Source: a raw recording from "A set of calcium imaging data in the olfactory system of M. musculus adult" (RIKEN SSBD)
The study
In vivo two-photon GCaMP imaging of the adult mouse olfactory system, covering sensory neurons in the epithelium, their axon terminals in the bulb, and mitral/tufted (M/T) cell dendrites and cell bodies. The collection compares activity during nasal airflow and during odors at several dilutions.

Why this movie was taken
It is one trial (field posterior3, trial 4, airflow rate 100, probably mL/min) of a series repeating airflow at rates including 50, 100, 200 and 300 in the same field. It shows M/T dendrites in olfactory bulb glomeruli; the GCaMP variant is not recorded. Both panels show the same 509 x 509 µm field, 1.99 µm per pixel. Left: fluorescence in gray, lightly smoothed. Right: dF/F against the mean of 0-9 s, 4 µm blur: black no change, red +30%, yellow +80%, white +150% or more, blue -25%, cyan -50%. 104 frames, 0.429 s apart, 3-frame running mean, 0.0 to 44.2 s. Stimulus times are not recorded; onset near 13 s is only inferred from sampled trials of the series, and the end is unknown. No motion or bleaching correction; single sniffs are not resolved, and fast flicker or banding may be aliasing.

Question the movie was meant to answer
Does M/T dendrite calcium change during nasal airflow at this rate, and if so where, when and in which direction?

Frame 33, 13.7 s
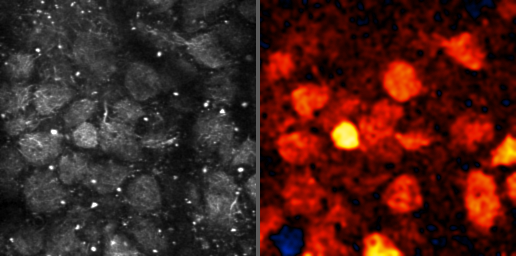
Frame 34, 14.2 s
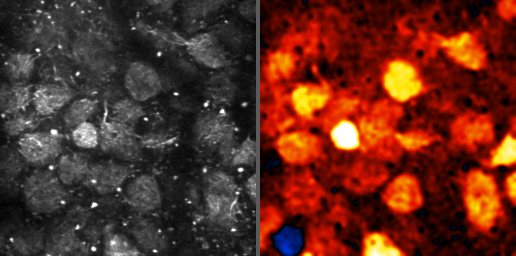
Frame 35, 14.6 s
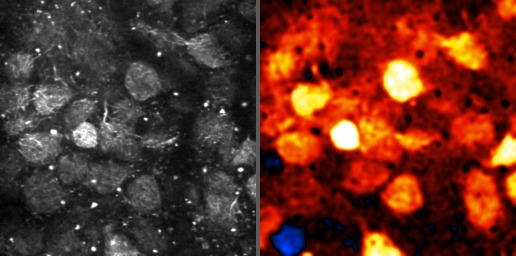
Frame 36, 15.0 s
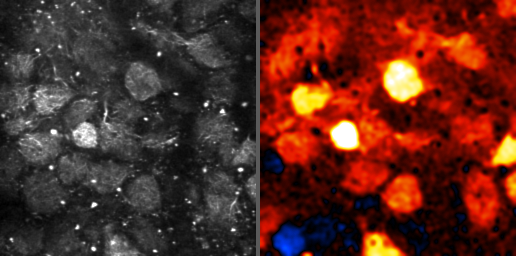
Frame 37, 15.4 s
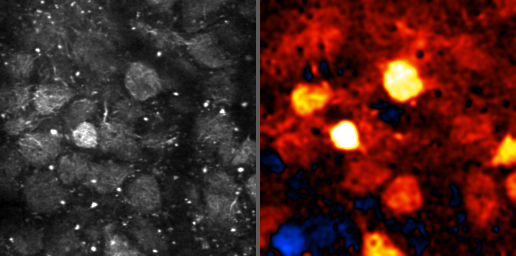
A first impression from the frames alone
Fast suppression reaches a flat floor near -20% and loses its usual fluctuation. Seen: this tuft falls at 13.7 s, within about one frame of its neighbors rising and without a clear rise of its own. It reaches about -20% by 15.9 s and stays there until about 24 s, although it fluctuated visibly before airflow. Notes: repeat trials reach the same depth. Inference: the plateau may be a floor at which tonic calcium in the tuft is nearly abolished, so the drop would measure resting activity above indicator background. The speed allows feedforward inhibition or sudden loss of tonic sensory drive. A stable partial suppression would look the same.

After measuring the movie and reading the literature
Airflow stills one glomerulus's restless resting signal
When air flows through the mouse's nose, one glomerulus (a cluster where smell signals are relayed) dims within about a second to a nearly flat level and loses most of its normal flickering for about ten seconds before recovering, in all six trials examined, though how much hidden activity remains was not tested.

What could not be tested comes first. Calling the plateau a floor needs the fluorescence of this glomerulus when silenced, and its cause needs recordings of its sensory terminals. Neither exists here.

What is seen is robust but narrow: one glomerulus in one field, in 6 of 6 movies. Before airflow it brightens and dims over seconds as a unit, its halves correlating at 0.98-0.99. When airflow begins it is half-way down at 13.6-14.05 s, close to its neighbours' half-rise, and stays low until 24.5-25.3 s. There its fluctuation is 0.06-0.21 of the earlier value. In a blind grid, 132-158 sites per movie fluctuated beforehand, and the only sites losing three quarters of that in three or more movies lie in this tuft. Surroundings and drift do not explain it.

The flatness is not perfect. Three trials keep a shared residual, three creep up by about 0.3 %/s, and the main trial is still settling until about 20 s. The stated -20% is also uncalibrated: the gray panel, apparently with a black level removed, reads -32%. The three-frame running mean applies throughout, so it cannot by itself flatten one period, but it could hide sniff-rate modulation.

Is it a floor? Depth does not grow from rate 100 to 300, as the first reader required. But rate 50, one trial, is shallower and equally flat, and 300 is shallower than 200. My linear estimate left under 1% of resting brightness as activity. A simulation shows how much that depends on the indicator: with GCaMP-like cooperativity, the same loss of fluctuation arises if activity calcium falls only to roughly 10-50%. Nearly all the activity-dependent light seems gone, about 80-98% in those models; calcium and firing need not be. I put near-bottom of the indicator range at about 0.6, and nearly abolished calcium at about 0.4.

The cause is open. Timing fits inhibition from neighbours, but paired imaging elsewhere found M/T suppression nearly always accompanied by reduced glutamate (PMC8059884). The nearest known result is suppression of individual tufted and mitral cells by clean air (PMC6597857). What remains new is a repeatable, whole-glomerulus airflow plateau with collapsed variance. The likely source paper, Iwata et al. 2017, could not be opened and may show it. A spike or input block in this glomerulus would decide whether fluorescence falls further.

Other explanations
1. Stable partial suppression, looking flat because GCaMP compresses low calcium: about 0.3. FOR: rate 50 flat but shallower; the simulation. AGAINST: no graded depth from 100 to 300.
2. Sniff-rate entrainment averaged away by 2.3 Hz sampling and the 3-frame mean: about 0.07. FOR: sniffs are unresolved. AGAINST: the mean falls by about a third (gray), and no beat is obvious in the traces. Not excluded.
3. Artefact: about 0.03. AGAINST: ring -4.9 to +3.2%, drift at most about 1 px, recovery, both panels, six repeats.
Mechanism A, inhibition from other glomeruli. FOR: near-simultaneous with neighbours' rise; several neighbours dip after their peak. AGAINST: no deepening as excitation grows, though a floor would hide it.
Mechanism B, lost sensory or glutamatergic drive. FOR: PMC8059884. No terminals imaged here. Undecided.

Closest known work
Nearest: PMC6597857 (passages read). Same: inhaled clean air alone suppresses M/T-type cells seen with GCaMP (21 of 231 superficial tufted, 2 of 89 mitral), and detectability depends on baseline activity. Differs: single cells and single inhalations, no plateau or variance test in the passages read.
PMC8059884 (passages): M/T calcium suppression nearly always with reduced glutamate; odors, no floor test in passages read.
PMC13116878 (passages): tonic glomerular calcium with fluctuations, partly lost on nostril plugging, and a calibrated silent level; drugs and ratiometric sensor, no airflow-evoked floor.
PMC3578271 (passages): INHIBITED juxtaglomerular neurons, calcium fall checked with spikes; odors.
PMC11908152 (passages): M/T suppression grows with excitation elsewhere; odors, awake.
PMC3027679 (passages): deodorised airflow changes M/T firing in rat; 75% of units were null with airflow off, the opposite direction.
PMC7378796 (passages): sniff locking.
Left as new: in one glomerulus, an airflow-evoked plateau with collapsed variance.

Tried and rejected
Motion, focus or bleaching: rejected. Clipping: gray reproduces the shape. Insensitive measurement: the same ROI gives half-ROI r 0.98-0.99 outside airflow. The 3-frame mean: it acts on the whole movie, so it cannot make only the plateau flat, but it can hide sniff-rate modulation. Hand-picked comparisons: replaced by a grid; a few other sites also quieten in single movies, and glomerulus B reaches about -20% with shared SD as low as 0.33-0.48% in 100_1 and 100_4, so quieting is not strictly unique in a given trial. Residual activity below 1%: withdrawn as an estimate of calcium after the simulation. Absolute brightness as a floor test: inconclusive.

